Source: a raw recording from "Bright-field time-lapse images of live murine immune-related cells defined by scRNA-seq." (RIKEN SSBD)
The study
Single live mouse cells were filmed in bright field, then isolated by an automated cell picker and profiled by single-cell RNA sequencing, which gave each cell its type. One set covers three cell lines (T cell, leukemia, hematopoietic progenitor); the other covers primary peripheral blood mononuclear cells (CD4+ T, CD8+ T and B cells).

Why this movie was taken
It is one of many recordings in a collection that pairs live images of single cells with a sequencing-defined type; it was not chosen for any event. It shows one primary mouse CD4+ T cell. No treatment, stimulus or control is recorded; medium, temperature and substrate are unknown. Nikon Ti2-E inverted microscope, 20x objective, one focal plane, greyscale transmitted light with no fluorescent marker: brightness is optical contrast and depends on focus. 30 frames, 1 min apart, 0 to 29 min. The field is a 32 x 32 µm crop, enlarged 4x (bicubic) from 100 x 100 px, so the added pixels carry no extra detail; 0.08 µm per pixel as shown. Contrast is fixed; no frames were dropped or averaged. The crop appears to be re-centred on the cell in each frame (inferred), so travel across the dish cannot be read.

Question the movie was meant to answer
What do the shape, outline and internal texture of a live CD4+ T cell look like in bright field, and do they change over 29 min?

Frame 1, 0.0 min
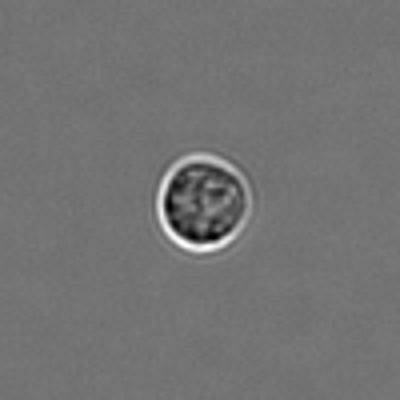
This CD4+ T cell is rounded and unpolarised, as expected of a resting lymphocyte that is not crawling. Its body is about 6.5 to 7.5 µm across, depending on whether the bright rim is counted, and it shows no leading lamella, trailing uropod or bleb. That small size fits a quiescent cell better than an activated blast, which is usually larger, though nothing recorded here tests activation.

In resting T cells generally, a nucleus packed with condensed chromatin fills most of the cell, leaving a thin shell of cytoplasm with a few mitochondria. Cortical actin and myosin, anchored to the membrane by ERM proteins, keep the surface tense and the cell round. Chemokine or antigen-receptor signals can loosen that cortex and polarise the cell within minutes.

The mottled interior probably mixes chromatin clumps with overlying organelles, which unlabelled bright field cannot separate. The continuous, sharp edge suggests an intact membrane but does not prove viability. One side is slightly flattened and has a weaker rim; this could be mild cortical asymmetry, a small protrusion out of plane, or cell tilt and focus.

With no known stimulus, the series asks whether this cell holds its shape and texture or spontaneously remodels over 29 minutes.

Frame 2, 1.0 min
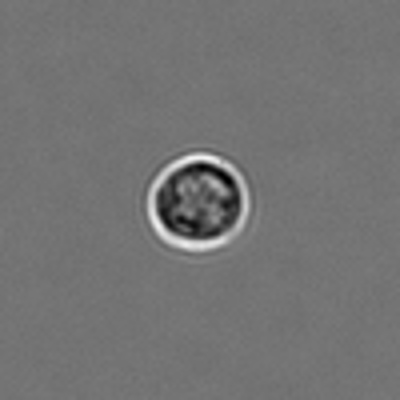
The T cell keeps its round, unpolarised form, so its cortex is still holding the surface under tension, with no lamella, uropod or bleb. Its body goes from nearly circular to slightly oval, only a few tenths of a micrometre longer on one axis, and shows no clear change in size. The weak, flattened side seen earlier is gone, and a different shoulder now looks a little flat, which argues against a fixed front or a growing protrusion.

The interior changed much more: the scattered mottling is replaced by a paler central region with a dark crescent beneath part of the edge. Chromatin is unlikely to reorganise this far in a minute. More probably the loosely attached cell turned, showing another side of its nucleus and organelles; thermal motion alone can rotate a free cell this size by tens of degrees per minute in watery medium. Organelle movement, mild cortical remodelling or a focus shift could contribute, and one focal plane cannot separate them.

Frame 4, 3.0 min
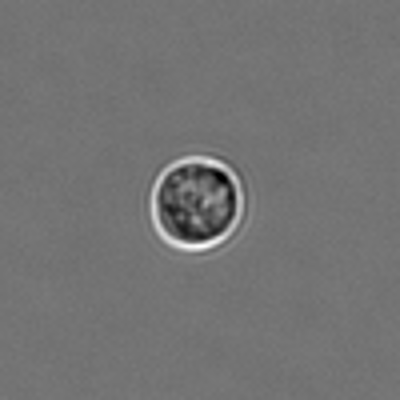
The T cell stays round and unpolarised, with no lamella, uropod or bleb, so its cortex still contains the surface evenly and nothing suggests crawling or spreading. Its slightly oval profile rounds up again by 3 min: the long axis shortens by roughly half a micrometre while the other barely changes. Turning of a slightly non-spherical cell, or small cortical tension changes, could explain this; real volume loss cannot be inferred, because the rim also thins, which points to some change in focus or height.

The interior keeps rearranging, yet not everything is lost each minute. The dark crescent under one shoulder extends along the edge at 2 min, then shrinks to a compact patch near the same place. That persistence weakens the earlier idea of free tumbling: the cell may be rocking or loosely tethered, with organelles shifting in its thin cytoplasm. The patch could be denser cytoplasm or peripheral chromatin, or an optical effect of the curved edge.

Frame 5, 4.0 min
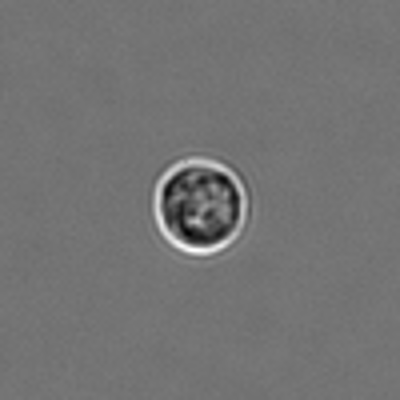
The T cell is still resting in form: its cortex holds a near-circular outline about 7.5 µm across including the rim, with no lamella, uropod or bleb. Any size difference from 3 min is too small to read as swelling or spreading, and a tiny nick in the rim is near the resolution limit, so it is not evidence of a protrusion.

The interior keeps changing in part. The compact dark patch under one shoulder stays in place but fades, while dark material now lines more of the edge and curves inward around a bright spot on the opposite side. A similar bright spot was there at 3 min. If it is the same one, it moved roughly half a micrometre while the patch did not, so simple in-plane rotation of the whole cell does not fit. Slight rocking, or mitochondria and vesicles shifting in the thin cytoplasm, is more likely, though a small focus change could also redraw these contrasts. Neither suggests polarisation.

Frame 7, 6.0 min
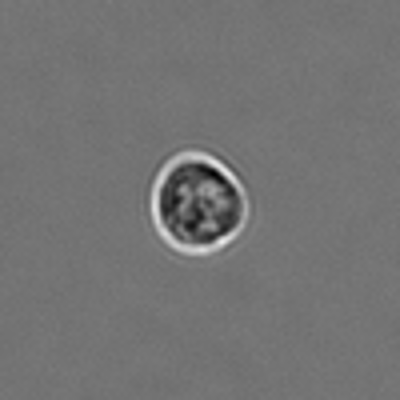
The T cell now leaves its near-round form, the clearest shape change so far. It becomes slightly oval by 5 min, then by 6 min a blunt egg shape with a rounded corner on one side between two flattened flanks. Its longest dimension, now about 8.5 µm including the rim, does not run through that corner but toward a second, tighter end about a third of the way round the cell. This goes beyond the earlier wobble, so the idea of a cortex holding the surface evenly no longer fits.

Probably cortical actomyosin tension has become uneven, letting cytoplasm push the surface outward where the cortex is weaker and leaving straighter flanks where it pulls harder. A slight indentation beside the corner, hinted at by 5 min, would fit, but it is near the resolution limit. A lopsided cell turning is an alternative. The broader rim suggests some change in focus or height, so the larger profile does not prove swelling or spreading.

The interior pattern is again redrawn, with a dark band under one straight flank. No thin lamella or uropod is visible, so this may be early polarisation or a passing deformation.

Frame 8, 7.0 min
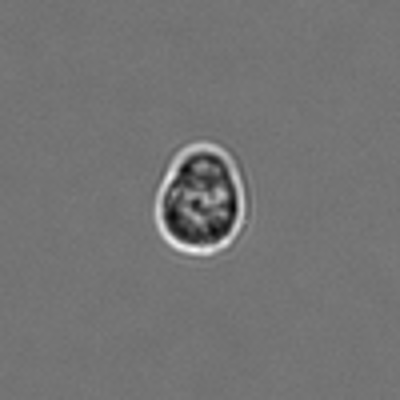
The T cell's deformation grows into a clear end-to-end asymmetry. It is now pear-shaped, about 9 µm long by 7 µm wide including the rim, with one broad rounded pole, one narrower pole and a faint waist on one flank. This makes the passing wobble of the first minutes an inadequate explanation. The cell lengthens as it narrows, with little change in projected area, so it is probably redistributing its contents rather than swelling.

Uneven actomyosin contraction, squeezing cytoplasm toward a softer pole, would fit. The narrow pole rises from the tighter end already present at 6 min, and the long axis has swung by only about 20 degrees, while the separate side corner has flattened. So one of two earlier bulges seems to have grown at the other's expense, without a large turn of the cell in the plane. The interior is too rearranged to confirm this.

Darker material now separates a pale patch in the narrow pole from the rest; perhaps the nucleus fills the broader part and organelle-bearing cytoplasm the narrow one. In crawling T cells generally, the nucleus sits ahead of a trailing uropod, but without visible travel neither pole can be called front or rear.

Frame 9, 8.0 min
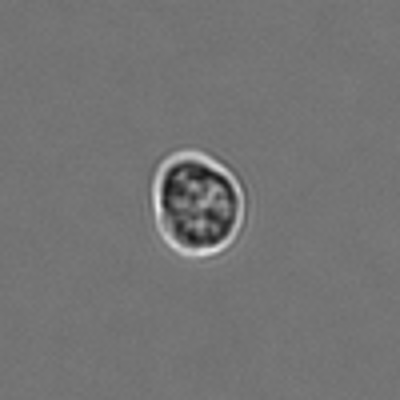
The T cell partly relaxes its pear shape without returning to round. It shortens from about 9 to 8.6 µm including the rim while its width changes little, and the narrow pole becomes broader and leans toward the flank that carried the waist. The waist itself is not lost: a shallower concavity now lies lower on that same flank, and the opposite flank has straightened beside the pole. This weakens any reading of the pear shape as a fixed polarised form, although the narrow pole stays at the same end of the cell.

The concavity and the pole have both moved the same way round, so a modest in-plane turn could explain part of the change, but not the newly straight flank or the blunter pole. Cortical actomyosin probably tightened along one side and relaxed beside the old waist, shifting the bulge sideways; a lopsided cell rolling about its long axis could look similar. The smaller profile does not establish volume loss.

The pale patch set apart in the narrow pole is no longer distinct; pale and dark patches now spread through the cell, so the suggested split between nucleus and organelle-bearing cytoplasm loses support. A grey strip inside the rim on the lower part of the former waist flank could be thin cytoplasm or a tilted edge.

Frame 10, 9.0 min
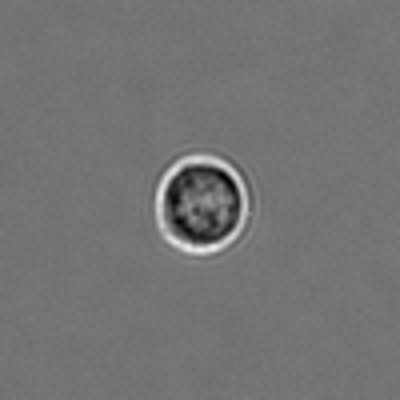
The T cell rounds up again, reversing most of the asymmetry that built up from 5 to 7 min. The straight to concave flanks bulge back into smooth curves and the narrow pole disappears, leaving a slightly oval body about 8 by 7.5 µm including the rim. This favours a passing deformation over the start of stable polarity.

Cortical actomyosin tension has probably evened out, letting internal pressure restore a near-round surface. Actin networks generally turn over within tens of seconds, so recovery within a minute is plausible. Alternatively, a still-lopsided cell may have rolled until its long axis pointed partly toward the viewer.

A mostly dark border now surrounds a paler, mottled centre, which may reflect a thicker, rounder cell, although the broader, brighter rim means focus could contribute. The grey strip along the lower former waist flank persists faintly, so that side may not have turned far. A tiny speck just outside the opposite edge lies within about 15 degrees of a similar one at 7 min; it could be a thin surface process or an attached particle, and is too small to call a protrusion.

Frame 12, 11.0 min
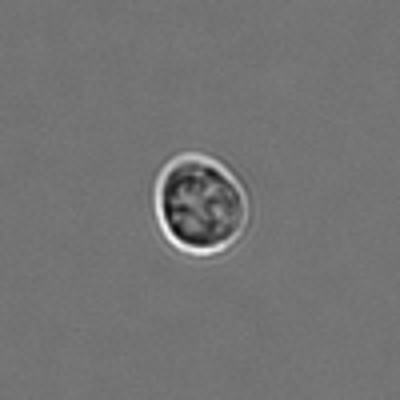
The T cell deforms again within a minute of rounding up, so 9 min was a pause rather than a lasting return to rest. By 10 min one flank has flattened and the cell is a blunt wedge. That flank is still straight at 11 min, when the cell is egg-shaped, about 8.4 by 7.3 µm including the rim. The narrower end and long axis return to within a few degrees of where they stood at 8 min, so the cell seems to deform along a remembered axis.

At the end of the straight flank, the surface folds inward at 10 min as a small notch in a faint stretch of edge. This is close to where specks sat at 7 and 9 min, so they may have marked a real local disturbance. By 11 min the notch has smoothed over, but the edge there remains faint. Probably the cortex pinched locally and then relaxed, leaving a thinner or tilted margin; a small bleb or fold above the focal plane could look similar. No clear lamella has formed.

Dark material stays beneath the straight flank while the rest of the interior is redrawn, arguing against simple in-plane turning. Repeated cortical remodelling about the same axis fits best. Free rolling is less likely, since it would not bring the narrow end back to one place, but rocking remains possible.

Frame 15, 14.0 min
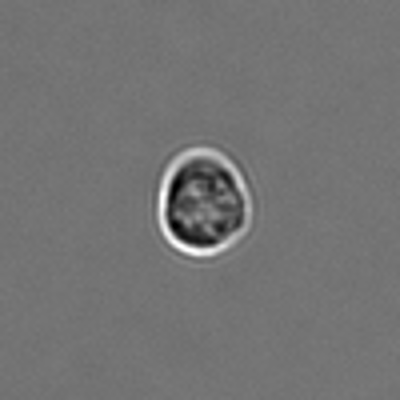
The T cell runs through another relax-and-deform cycle. By 12 min the straight flank has bulged out and the body is closer to round. By 13 min that flank straightens again and a blunt pole forms at the same end as before. By 14 min the cell is egg-shaped, about 8.8 by 7.5 µm including the rim. From 13 min it lengthens by about 0.4 µm and widens by about 0.2 µm, so its projected area grows by roughly 8%. Contents may have shifted toward the pole while a lopsided body tilted or flattened; the profile alone cannot show swelling.

The faint-edged side stays in place from 11 to 13 min, kinks slightly at 13 min, and by 14 min forms a small shoulder with a flattened to faintly concave stretch below it. Together with the notch at 10 min, this suggests a cortical region that repeatedly yields and retightens, perhaps because actomyosin or its membrane anchoring is weaker there. The faintness itself is poor evidence: that side also had the weaker rim at 0 min and when the cell was smooth, so lighting or tilt may set it.

Much of the interior is redrawn, including a pale arc near the pole visible only at 13 min, but a dark border on the strongly outlined side persists and the pattern at 13 and 14 min is partly shared. That argues against free turning, though rocking remains possible. No lamella or uropod is visible.

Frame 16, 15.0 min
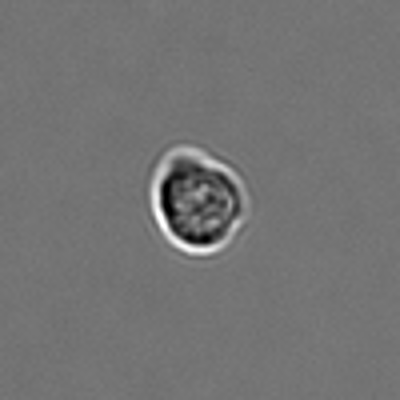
The T cell now concentrates its deformation into a local bulge: the broad pole seen at 14 min narrows and shifts toward the strongly outlined flank, forming a blunt cap about 4 µm wide. A shallow concavity separates the cap from the opposite flank, while the rest of the body is rounder.

The cap is smooth and grey inside, whereas the rounded body stays mottled with a dark border. Probably cytoplasm poor in large organelles has moved into the cap while the nucleus remains in the body, though unlabelled contrast cannot confirm this. Contraction elsewhere could have pushed it out as a broad bleb where the cortex yielded; actin-driven protrusion is also possible, and one-minute sampling cannot separate them.

The faint-edged side keeps its shoulder, and the indentation below it sharpens into a notch. This supports a persistently uneven cortex there, although a thin or tilted edge remains possible. Two separate deforming sites argue against simple turning, but do not establish stable polarity.

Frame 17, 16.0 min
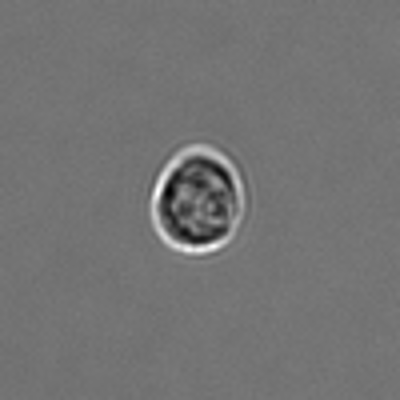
The T cell absorbs its local cap into a smoother, egg-shaped body within a minute, while staying elongated at about 8.8 by 7.5 µm including the rim. The concavity beside the cap fills out and the flank that carried the cap straightens, so the narrow pole moves back toward the cell's midline. The cap therefore did not simply collapse; its contents were probably redistributed as cortical actomyosin tightened on one side and relaxed on the other. Blebs in other cells commonly regain a cortex and retract over about a minute or two, so a broad bleb remains possible, as does rolling.

The smooth grey zone is gone, and mottled material with a dark border now reaches the pole. Organelles may have moved in, but tilt or focus could also have changed this contrast.

On the faint-edged side, the shoulder draws in and the notch shrinks to a slight kink at nearly the same place. That supports partial recovery of a persistently uneven cortical region, without stable polarity.

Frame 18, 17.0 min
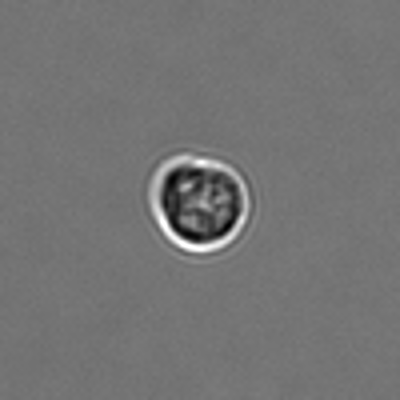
The T cell pulls in its narrow pole and moves back toward round, about 8.2 by 7.5 µm including the rim. Along its former long axis it shortens by almost 1 µm, while across that axis it widens by about half a micrometre, so projected area falls by only about 5%. Redistribution of its contents as cortical actomyosin tension evens out fits better than volume loss, though a lopsided cell tilting could look similar.

The recovery is incomplete. The flank that was straight at 16 min now bulges into a low shoulder near the earlier cap, ending in a small notch near the former pole. The shoulder's broader, greyer rim suggests a shallow bulge or fold, perhaps where the cortex yielded again, but a tilted edge is possible.

The old kink on the faint-edged side has smoothed out, and its rim is more continuous. This weakens the earlier idea of one fixed weak region: that cortex may have recovered while another site deformed, or the cell may have turned and carried the defect with it. The redrawn interior cannot decide. No lamella or uropod is visible.

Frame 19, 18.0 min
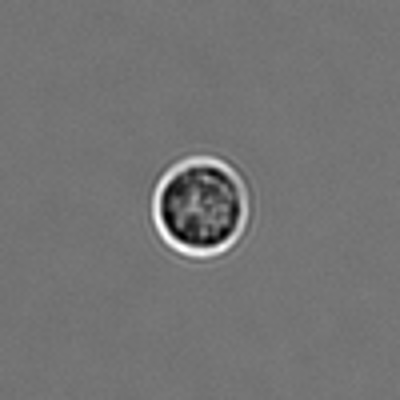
The T cell completes the recovery begun at 17 min, becoming one of its smoothest forms since deformation started. The low shoulder sinks back and the notch beside it closes, leaving a slightly oval body about 8.2 by 7.7 µm including the rim. Projected area barely changes, so loss or gain of volume need not be invoked.

Probably the cortex rebuilt or retightened over the bulge, so that tension is again nearly even and internal pressure rounds the surface. Reversal within about a minute would suit a small bleb or fold being reabsorbed, but the cell could also have rolled the defect out of view.

The interior is only partly redrawn: a pale forked streak above a dark patch resembles one at 17 min, shifted nearly 1 µm toward the former shoulder, while the bright spot near that shoulder is gone. If it is the same structure, rocking or organelle displacement accompanied the rounding. After the relapses following 9 and 12 min, this roundness may be only another pause.

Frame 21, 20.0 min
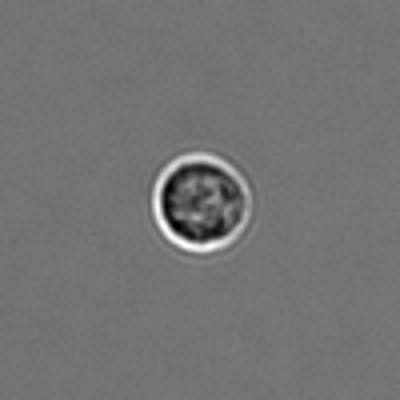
The T cell holds its near-round form through 19 min, then its cortex yields on one side by 20 min, so the recovery was another pause. At 19 min the body is still smooth, about 8 by 7.5 µm including the rim. A minute later it has widened by roughly half a micrometre toward a blunt corner, with one straightened flank leading into it, while the opposite side stays round.

Probably cytoplasm is pressing into a locally softer or less firmly anchored cortex while actomyosin tightens the straight flank. The corner has a thin, dim rim with a small grey zone inside, as might be expected if a shallow bulge is thinner than the body; a tilted edge could look the same, so growth in volume cannot be inferred.

A dark spot seen on that side at 19 min may be the patch now about 1 µm nearer the corner, consistent with organelles shifting or the cell rocking. The bulge is smaller than the 15 min cap, and no lamella or uropod marks a stable front or rear.

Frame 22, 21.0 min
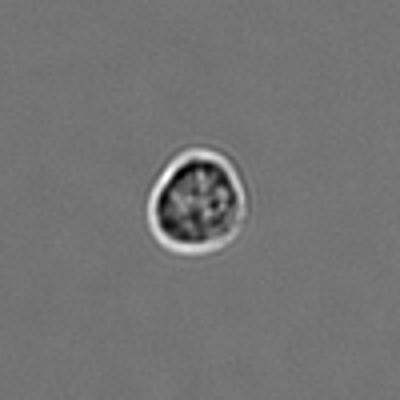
The T cell spreads its one-sided deformation into a rounded triangle, so the yielding seen at 20 min continues instead of being reabsorbed. The previously round flank opposite the bulge straightens, and a blunt pole forms between it and the other straight flank. The body lengthens by about 0.4 µm and narrows slightly, to roughly 8.4 by 7.8 µm including the rim. Actomyosin probably tightened along both flanks and pushed cytoplasm toward the pole and the broad base, without any need for swelling.

The faint-rimmed corner with its grey zone persists but now sits about 25 degrees further round, and the straight flank leading to it has swung the same way. A modest turn of the whole cell could explain that part, or the soft region may have moved along the cortex. Turning in the plane cannot create the newly straight flank, though rolling or tilt could. The dark spot now nearer the centre may be the earlier patch, but the match is uncertain. No lamella or uropod is visible.

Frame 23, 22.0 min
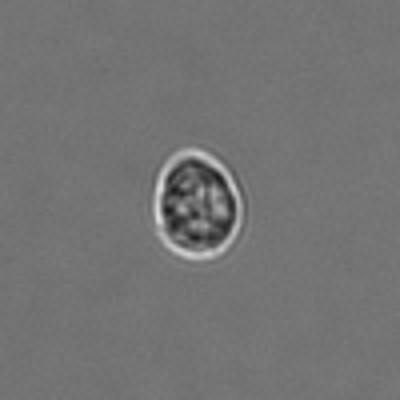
The T cell absorbs the soft corner and redistributes its deformation into one elongated egg, so the rounded triangle was a passing stage. It lengthens by about half a micrometre and narrows by about 0.5 µm, to roughly 9 by 7.2 µm including the rim. That matches the 7 min pear in size, but without its waist. Actomyosin has probably tightened around the cell's girth and pushed cytoplasm toward both ends. The thinner rim means the slightly smaller area is not evidence of volume loss.

The narrow pole stays near its place at 21 min, and it is also the end that narrowed at 7 to 8, 10 to 11 and 14 to 16 min; the long axis returns to within about 20 degrees each time. Such recurrence suggests a lasting internal or attachment landmark rather than random yielding, and a freely rolling lopsided cell would not give it, although rocking could. In chemokine-stimulated T cells the centrosome sets the polarisation axis (PMC12457651); whether it does so here is a guess.

The formerly faint corner now has a smooth, continuous edge and its grey zone is gone, while a small kink with a dim rim appears low on the opposite flank. The weak spot may have healed as another formed, but the kink is near the resolution limit. No lamella or uropod is visible.

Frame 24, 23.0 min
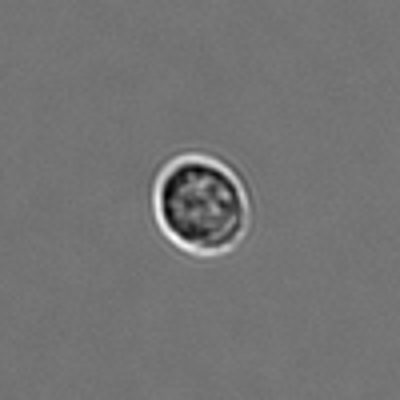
The T cell again swaps overall elongation for a one-sided bulge. Its narrow pole draws in and the body shortens from about 9 to 8.6 µm including the rim, while the lower part of the flank opposite the 22 min kink pushes out into a broad, rounded shoulder. The long axis tilts toward that shoulder and the kink smooths over, so that defect was brief or turned out of view.

Inside the shoulder, a thin pale arc runs parallel to the dim outer rim, roughly 1 to 1.5 µm within it, with a dark band between. This could be a shallow bleb: in other cells, membrane peels from the actin cortex, cytoplasm fills the gap and the old cortex briefly remains beneath. A nuclear edge, surface fold, tilted margin or optical fringe would also fit; the band is no wider than the dark border around much of the cell, so a cytoplasm-filled gap is not shown.

The soft corner of 20 to 21 min lay on this same flank, so that cortex may have yielded again after apparent healing. The broader, brighter rim suggests some focus or height change, leaving volume unresolved.

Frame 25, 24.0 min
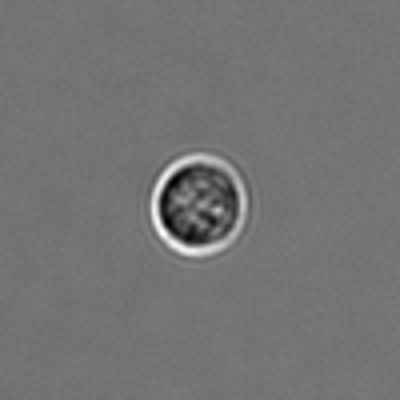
The T cell takes back its broad shoulder within a minute and returns to a smooth, slightly oval body, about 8.2 by 7.7 µm including the rim. This is close to the size and form it reached at 18 min. The bulged lower flank sinks into an even curve while the opposite upper flank fills out, so the contents were probably redistributed as cortical tension evened out.

The rim over the former shoulder is now continuous, but the dark band beneath it remains, and the pale arc fades without vanishing: a weaker one stays at nearly the same depth, with others under the upper part of that flank. A shallow bleb regaining its cortex and being reabsorbed could explain the outline, as could a fold or lopsided side rolling out of view. Arcs persisting beneath a smooth surface weaken the idea that the 23 min arc marked old cortex left behind by a bleb; a nuclear edge, surface fold or optical fringe could produce such lines.

The rest of the interior is largely redrawn, and earlier relapses make lasting rest uncertain.

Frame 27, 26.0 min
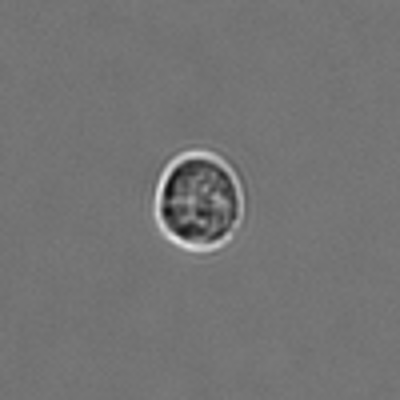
The T cell relapses and partly recovers again, so the smooth form at 24 min was another pause. By 25 min its upper flank, where pale arcs lay a minute before, caves into a shallow concavity. The adjoining side bulges into a broad, dim-rimmed shoulder with a greyer interior. Probably actomyosin tightened at the concavity while the softer cortex beside it yielded, though a fold or a tilted, lopsided body could look similar.

By 26 min the concavity fills and the shoulder draws in, leaving an egg-shaped cell about 8.3 by 7.2 µm including the rim. Its thinner rim leaves volume loss unproven. A small notch with a break in the rim remains low on the shoulder's flank, close to the bulge at 23 min. Recurrence there revives the idea of a persistently uneven cortex.

A dark patch near the lower edge persists throughout, arguing against extensive turning, although rocking remains possible. Neither lamella nor uropod is visible.

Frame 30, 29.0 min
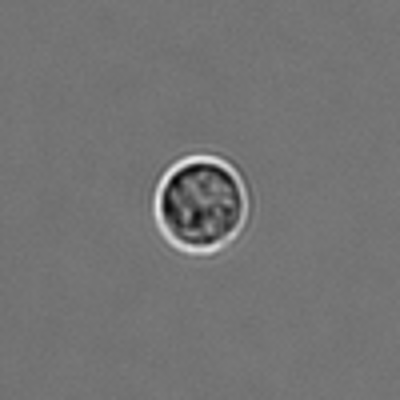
The T cell deforms and recovers once more. By 27 min the notch low on the shoulder's flank closes, while shallow dents form on the opposite lower flank and the upper shoulder flank. At 28 min the first dent has mostly filled, but the upper flank stays straight above a blunt, dim-rimmed corner. By 29 min the corner is absorbed, leaving a nearly round body about 8 by 7.5 µm including the rim.

Actomyosin tension probably rose locally, then evened out. The lower shoulder flank keeps a thinner rim, but that side has been fainter in almost every frame, smooth or not, so lighting or a tilted edge explains it at least as well as cortical weakness. Dark material along the opposite flank persists while much of the interior is redrawn, arguing against large turns.

Over 29 minutes, the cell moved from near-round quiet to repeated, reversible deformation. No elongated form lasted more than a few minutes, yet the narrow end formed at the same place each time, so the cell kept an axis without keeping a polarised shape. This suggests a live, active cortex rather than visible commitment to crawling or spreading, but rocking, focus changes and the lack of labels or controls leave the cause unproven.

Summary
A resting CD4+ T cell generally stays round because an actomyosin cortex, anchored to the membrane, resists internal pressure. When cortical tension becomes uneven, cytoplasm shifts toward the softer side. This cell stayed nearly round from 0 to 4 min, then became egg-shaped by 6 min and pear-shaped at 7 min, about 9 by 7 µm including the rim. It rounded up at 9 min and thereafter alternated between egg shapes, local bulges and near-round pauses. The strongest local deformation came at 15 min, when a blunt cap and a separate notch coexisted; the cap merged into the body by 16 min. The cell was smooth at 18 to 19 min, triangular at 21 min, elongated at 22 min, nearly round at 24 min, deformed again from 25 min and round at 29 min. Whenever it elongated, its narrow end formed at nearly the same place. Local, reversible cortical contraction and yielding about a remembered axis is the likeliest cause, although rocking, tilt and focus changes probably contributed. No lamella, uropod or lasting polarised shape appeared, and volume change cannot be judged.

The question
The movie answers this partly. The outline is clear: a small, sharply bounded cell, 7.5 to 8 µm across when near-round (0 and 29 min), that changes repeatedly to pear (7 min), capped and notched (15 min) and triangular (21 min) forms. These departures exceed the early wobble and reverse, usually within one to three minutes. Two of three other CD4+ T cells in the collection also deform repeatedly, while one stays nearly round, so restlessness is not peculiar to this cell but not universal. Internal texture is mottled, often with a dark border, and is largely redrawn each minute, though a few neighbouring frames (3 to 4 and 13 to 14 min) share much of it. What the texture represents is not answered: chromatin, organelles, rotation and focus cannot be separated in one unlabelled plane. Four cells cannot show what is typical of CD4+ T cells.

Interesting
1. The cell became restless after about 4 min, then paused near-round around 9, 12, 18 to 20, 24 and 29 min. This could be spontaneous cortical remodelling or a response to settling, temperature, light or medium; serum alone transiently polarises some naive T cells without displacing them (PMC10562802). Confidence is high for repeated shape change, low for cause or rhythm. Longer recordings of many cells with and without serum, with myosin or ROCK inhibition and varied illumination, would test it.

2. The long axis kept returning to one direction, within about 25 degrees in all twelve clearly elongated frames (7 to 26 min), with the narrow end on the same side. A fixed landmark such as the centrosome, which sets the polarisation axis in chemokine-stimulated T cells (PMC12457651), or an attachment point could explain this; so could an outside cue such as flow. Confidence is high for the recurrence, low for the cause. Labelling centrosome and nucleus while imaging the contact with the dish would test it. By contrast, the faint rim on one flank is weak evidence of weak cortex: it was there from 0 min and in smooth frames, and other cells in the collection also keep a fixed bright and dim side. The notches and bulges on that flank (10 to 16, 20 to 21, 23 and 25 to 26 min) are real shape changes, but dents formed elsewhere too.

3. The 15 min cap looked smooth and grey beside the mottled body, suggesting organelle-poor cytoplasm in a broad bleb. Confidence is low; actin-driven protrusion also fits. Imaging actin, membrane and nucleus every second would show whether membrane leaves the cortex first.

